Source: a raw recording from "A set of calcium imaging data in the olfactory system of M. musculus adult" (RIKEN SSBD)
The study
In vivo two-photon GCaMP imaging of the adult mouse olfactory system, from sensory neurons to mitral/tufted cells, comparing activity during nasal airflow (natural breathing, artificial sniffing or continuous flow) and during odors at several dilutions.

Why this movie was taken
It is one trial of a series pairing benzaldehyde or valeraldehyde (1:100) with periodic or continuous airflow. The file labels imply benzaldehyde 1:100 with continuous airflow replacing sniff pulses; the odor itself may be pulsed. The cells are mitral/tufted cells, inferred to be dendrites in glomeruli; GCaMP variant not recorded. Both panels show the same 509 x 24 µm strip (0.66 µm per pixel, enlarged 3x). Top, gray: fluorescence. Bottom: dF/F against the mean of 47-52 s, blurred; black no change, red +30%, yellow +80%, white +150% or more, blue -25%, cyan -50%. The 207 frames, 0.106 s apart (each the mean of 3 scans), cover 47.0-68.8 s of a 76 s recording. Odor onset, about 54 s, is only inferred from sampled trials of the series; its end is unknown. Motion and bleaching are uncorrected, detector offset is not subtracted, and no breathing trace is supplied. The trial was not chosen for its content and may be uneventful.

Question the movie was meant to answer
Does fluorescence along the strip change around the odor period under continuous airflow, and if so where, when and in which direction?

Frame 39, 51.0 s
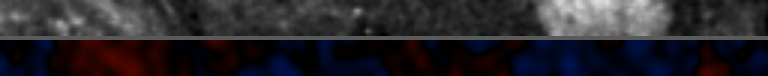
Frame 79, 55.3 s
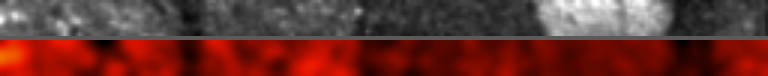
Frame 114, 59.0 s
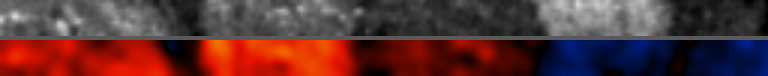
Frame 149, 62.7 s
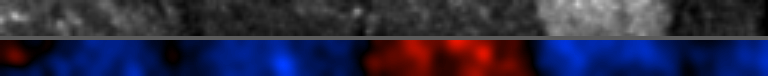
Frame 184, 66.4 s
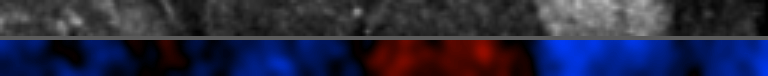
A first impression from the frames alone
Adjacent glomeruli fire in a fixed relay within each 0.60 s cycle. Frames: in each cycle the compartment next to the punctate end peaks first, the punctate end about 0.2 s later and the middle compartment about 0.2 s after that. At 59.0 s the first is high while the middle is low; at 58.7 and 59.4 s the reverse holds. The order is not a wave across tissue, because the leading compartment lies between the other two. It is present from the first response at 54.6 s. Established: glomeruli have different odor latencies relative to the sniff. Inference: a latency code persists under continuous airflow, paced by odor pulses instead of sniffs. The leading compartment's early drop, as the punctate end rises, could also mean that the stronger glomerulus cuts it short by lateral inhibition.

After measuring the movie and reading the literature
Neighboring smell units fire in fixed order
In one strip of a mouse's smell center, neighboring odor-processing areas brighten one after another in the same order on all ten 0.6-second cycles of an odor, but a similar order appears in plain pulsed air, so only part of the sequence can be credited to the odor.

Limits first. There are no blank pulses under continuous airflow, no valve record and no silencing, so neither an odor origin for the leading compartment nor lateral inhibition can be tested. The same M-L-R order already exists in odorless periodic air in 20 of 22 cycles.

The observation is correct. In all ten odor cycles the compartment beside the punctate end (M) peaks first, the punctate end (L) 0.16-0.19 s later and the middle one (R) about 0.33-0.38 s after M. Before the odor the same fit finds no locking. Phase is flat within compartments and steps at their borders. Three-scan averaging limits resolution but cannot reorder areas imaged in the same frame. Subtracting the signal of the dark gaps, which rises by 24% here and 108% in the replicate, leaves M, L and R in order in both benzaldehyde continuous trials.

The exact relay repeats in the one same-condition replicate (10 of 10 cycles). For valeraldehyde under continuous flow it loosens to 3 and 7 of 10, because L and R coincide. The benzaldehyde periodic trial keeps the order, but its odorless air already had it.

The clearest odor-dependent element lies outside the finding: the bright compartment B peaks after L in 30 of 30 benzaldehyde cycles and 0 of 30 valeraldehyde cycles, three trials each, and gap subtraction does not undo this. Odorless air looks like benzaldehyde (22 of 22). I therefore prefer parallel, partly odor-dependent latencies of separate glomeruli under pulsed drive, at about 75%. Pulsed odor, cell type and cause are inferred. B is weak in the main movie, L may contain two units, and L's lag shrinks through valeraldehyde trials.

M's early slot is ambiguous. It half-rises first in 4 of 4 continuous trials, yet it is also the strongest responder to odorless air in 2 of 2 periodic trials. A valve pressure response would look the same.

Truncation of M by L remains open. For it, M never falls before L rises in 30 benzaldehyde cycles, and in trial 133 M is narrower when L is larger (rho -0.63, p 0.052). Against it, M falls first in 9 of 10 and 4 of 10 valeraldehyde cycles, and across five movies M is wider when L is larger (rho +0.51).

The nearest opened paper, a preprint, reports a latency-rank swap of glomeruli between methyl valerate and benzaldehyde; odor-specific glomerular sequences are established. The probable source, Iwata and colleagues 2017, concerns phase coding of odor identity and is known here only through citations. The finding is real and reproducible in its condition, but ordinary: one strip, a known kind of code.

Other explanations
1. L cuts M short by lateral inhibition: not tested directly (needs silencing); indirect evidence is mixed, about 20% as a contributor (raised from 10%).
For: M's steepest fall never precedes L's steepest rise in benzaldehyde (0 of 30 cycles, 3 movies); in 133 M is narrower when L is larger (rho -0.63, p 0.052); M is suppressed in 135 while L is strong.
Against: in valeraldehyde M falls before L rises in 9 of 10 cycles (133) and 4 of 10 (132); pooled over 5 movies M is wider, not narrower, when L is larger (rho +0.51; within-movie 0.47, 0.49, 0.77, -0.18, -0.63; pooled cycles are not independent). Calcium decay blurs this test. Inhibition by B or off-strip glomeruli is open.
2. M's early peak is a pressure or flow response to the odor valve: not excluded, about 35% as a contributor (raised). M is the strongest airflow responder in 2 of 2 periodic movies, and half-rises before the rest in 4 of 4 continuous movies. The needed control, blank pulses under continuous flow, is absent.
3. Traveling wave: rejected; the leader lies between followers and phase is flat within compartments.
4. Motion, clipping, averaging, aliasing: unlikely in 129 (shift 0, 5.7 frames per cycle). Averaging three scans smooths to 0.106 s but cannot reorder compartments imaged in the same frame. Shifts of 1-2 enlarged pixels occur in 128, 132 and 135.
5. Neuropil bleed: does not explain M versus L, nor the B/L swap after subtraction. It does make R uncertain in valeraldehyde (132 R goes from +243 to +572 ms with x2 subtraction).

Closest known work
Nearest: PMC12236928 (opened; preprint): latency ranks of glomeruli swap between methyl valerate and benzaldehyde, with a short early window of excitability then broad inhibition. Same: odor-dependent order with a benzaldehyde-versus-other swap. Differs: timed from inhalation, other glomeruli. Left as new: only the same kind of swap under continuous nasal airflow, in one strip, probably already in the unread source paper.
PMC4267717 (opened): states that glomeruli activate in odor-specific time sequences; optogenetic behavioral test.
PMC6597857 (opened): diverse inhalation-linked mitral/tufted latencies with artificial inhalation; single sniffs.
PMC8127944 (opened): mitral/tufted glomeruli follow plume fluctuations; awake, widefield.
PMC3027679 (opened): rat, continuous odorless nasal airflow gives no slow rhythm, as here.
PMC6367436 (opened): strong lateral inhibition is scarce (about 5% of surrounding glomeruli) but found mostly in cells locked to the first half of respiration.
PMC7378796, PMC12506969, PMC13116878, opened: cite Iwata 2017.
PMC3610170 (opened): mitral/tufted dynamics anesthetized versus awake; passages read do not address glomerular order.

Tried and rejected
Motion, repeats and clipping as causes; traveling wave; neuropil subtraction x1 and x2. My first draft treated truncation by L as failing its tests and counted 131 as an independent repeat; cycle counts in a check do not support either, so both are withdrawn. It also quoted only the main movie's gap signal (24%); it is up to 108% in 128. Not runnable: valve log, unaveraged scans, blank pulses under continuous flow, silencing.

